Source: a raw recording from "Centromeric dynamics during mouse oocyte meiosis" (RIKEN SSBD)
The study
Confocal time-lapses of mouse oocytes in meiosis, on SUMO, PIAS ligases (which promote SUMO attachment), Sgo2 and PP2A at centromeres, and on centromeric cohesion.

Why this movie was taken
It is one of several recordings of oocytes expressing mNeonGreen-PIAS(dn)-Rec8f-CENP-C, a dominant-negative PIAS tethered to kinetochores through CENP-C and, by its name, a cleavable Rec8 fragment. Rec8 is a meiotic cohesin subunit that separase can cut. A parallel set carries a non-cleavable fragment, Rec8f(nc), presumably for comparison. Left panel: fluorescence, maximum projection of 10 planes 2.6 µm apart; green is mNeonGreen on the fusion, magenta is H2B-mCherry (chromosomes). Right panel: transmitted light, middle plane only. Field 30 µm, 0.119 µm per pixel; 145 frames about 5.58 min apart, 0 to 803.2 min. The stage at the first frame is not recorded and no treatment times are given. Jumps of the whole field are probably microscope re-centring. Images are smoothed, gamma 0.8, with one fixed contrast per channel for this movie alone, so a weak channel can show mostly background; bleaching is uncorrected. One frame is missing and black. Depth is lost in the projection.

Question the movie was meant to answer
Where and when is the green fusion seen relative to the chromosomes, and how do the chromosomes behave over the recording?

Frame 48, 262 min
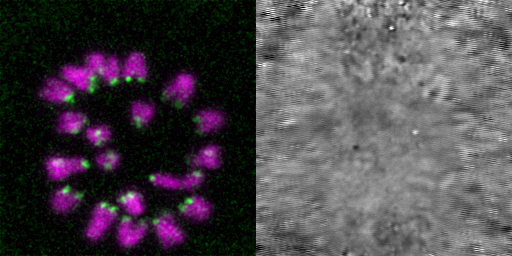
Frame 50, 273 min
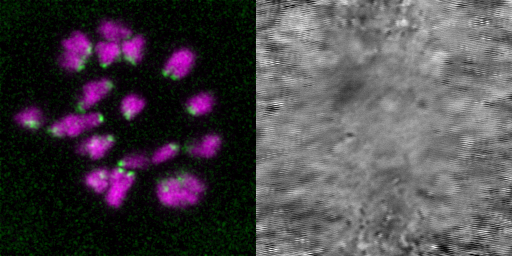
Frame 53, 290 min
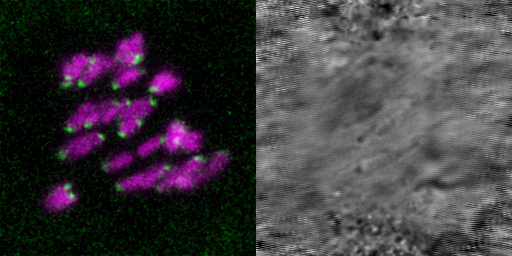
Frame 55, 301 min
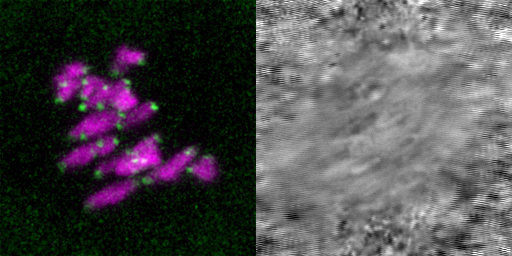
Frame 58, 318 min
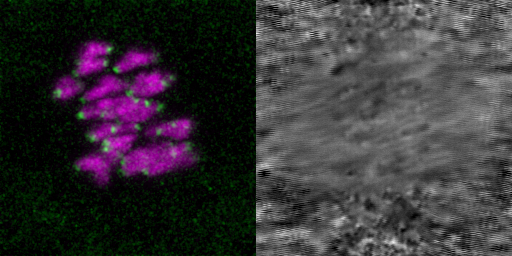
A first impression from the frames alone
Possible early homolog separation: two aligned bodies, each with only an outward PIAS(dn) focus and little chromatin between them. Seen: a slim body with one terminal focus lies against a neighbour from about 206 min. At 273 min two collinear pieces have clear foci only at their far ends. At 290 min a dark gap separates them, and by 301 min crowding hides them. Most other stretched bodies keep continuous chromatin between their end foci. Inference: one pair of homologs may have lost its chiasma or never had one, leaving two univalents hours before any anaphase. Univalents attach poorly, so this could explain both the poor plate and the missing anaphase. Two unrelated neighbours, or thin chromatin below the display level, fit almost as well.

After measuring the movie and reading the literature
One chromosome pair stretches until its middle gaps
In three of six recorded mouse egg cells, one joined pair of matching chromosomes is drawn out until little DNA signal is left in its middle, hours before division; whether the two halves have really come apart is not shown, and in one cell they seem to pull back together.

Three tests that the reader's claim of separation needs could not be run: a bridge search in raw z-stacks, tracking beyond 301 min, and a wild-type comparison. Separation is therefore not shown.

What is seen is one pair in one oocyte. Soon after envelope breakdown (73-78 min) the chromosomes form a ring. From about 201 min one slim V, with one green focus on each tip, lies on its lower right flank. As the spindle becomes bipolar it straightens. Its foci move from 4.0 um (frame 43) to 7.9 um apart (frame 53), and joint H2B falls, not quite steadily, from 0.48-0.71 of arm level to 0.33 at 273 min and 0.22 at 290 min; eleven comparison rod traces stay at 0.64-0.88.

The pieces very probably belong together. Together they hold 1.0-1.2 average bivalents, and four of four counted frames give 20 bodies with the pair taken as one, though outlines were resolved by eye. Counted apart they give 21, against the reader's own refuting test. No green focus sits at the inner ends. 'Never had a chiasma' is unlikely, since they travelled joined for over an hour.

An automatic screen then looked for slim two-focus bodies with a central gap in all six movies. It recovered this pair at frame 50 but missed frame 53, recovered L47, and gave two false hits among eight. It also found one that my eye had missed, in the non-cleavable oocyte L13 at frames 41-42 (ratio 0.14 and 0.30, content about one bivalent). So 3 of 6 oocytes show it, 2 of 4 cleavable and 1 of 2 non-cleavable, and cleavage of the Rec8 fragment is not needed. In L16 the screen found nothing to measure.

Still joined is the likelier state. Two frames after the L13 gap a short continuous body with both end foci lies in the same place, and in L47 the pieces come closer; identity is inferred in both. A ridge stays in the frame 53 gap, though blur could make it. Against this, L47 falls to 0.10 with no clear ridge. Projection and smoothing cannot make a dip that neighbours lack, but they can hide a thin bridge and shorten distances.

Sakakibara et al. saw bivalents of aged oocytes lose visible H2B in the middle while staying aligned, calling them univalents only after independent oscillation. By that rule this is an overstretched bivalent, short of their 12 um. It does not explain the missing anaphase: L13, with a similar gap, divided, and rare unpaired chromosomes do not stop meiosis I. Cause and any role of PIAS are untested. Only the setting is new.

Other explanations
1. True separation into two univalents (about 0.18). For: ratio 0.22 here, 0.10 in L47. Against: no independent movement seen; likely re-shortening in L13.
2. Never-linked univalents (about 0.02). Against: they touch and move together with joint H2B at 0.48-0.71 for over an hour.
3. Two unrelated neighbours (about 0.07). For: the screen gave 2 false hits of this kind among 8. Against: half content each, one focus each, 21 bodies if counted apart.
4. Display or projection artefact (under 0.05). Smoothing and fixed contrast cannot create a dip that nearby rods lack, but projection shortens distances, blurs the gap and hides tilt; chromatin below detection would look the same.
5. Construct effect: no control; present with both constructs, so cleavability of the Rec8 fragment is not supported as the cause.
6. The pair explains the poor plate and missing anaphase: not supported. Rare achiasmatic or misaligned chromosomes do not affect meiosis I. L13, with a similar gap, went on to divide by frame 90-110, and L16 has a poor plate with no gap detected.

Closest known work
PMC4507009 (Sakakibara 2015, passages opened), nearest. Same: live H2B-mCherry, a bivalent stretches at metaphase entry until no H2B is seen in its middle while the homologs stay on the spindle axis, for up to 233 min; some later oscillate as univalents. Differs: 16-month-old oocytes, hyperstretching over 12 um, no univalents in young ones; here age is unrecorded, a PIAS(dn) fusion sits at kinetochores, 2D distance reaches about 8 um. Left as new: only the setting, and a possible re-shortening in one oocyte.
PMC3898714 (passages opened): many univalents arrest meiosis I, a rare one does not.
PMC12618256 (passages opened): states the known link from cohesion loss to univalents.
PMC4755749, PMC5347135 (abstracts only): bivalent disintegration and wider kinetochore spacing in ageing human oocytes.

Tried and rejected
Following the halves past 301 min failed: crowding. A slim piece protruding at frames 65-68 and 91 was considered as one half but continuity is lost; not used. Frames 51-52 not measured: one half is covered. Frame 54 trace discarded as evidence but reported. My first claim, gaps in 0 of 2 non-cleavable movies, was wrong: the screen found nc L13.

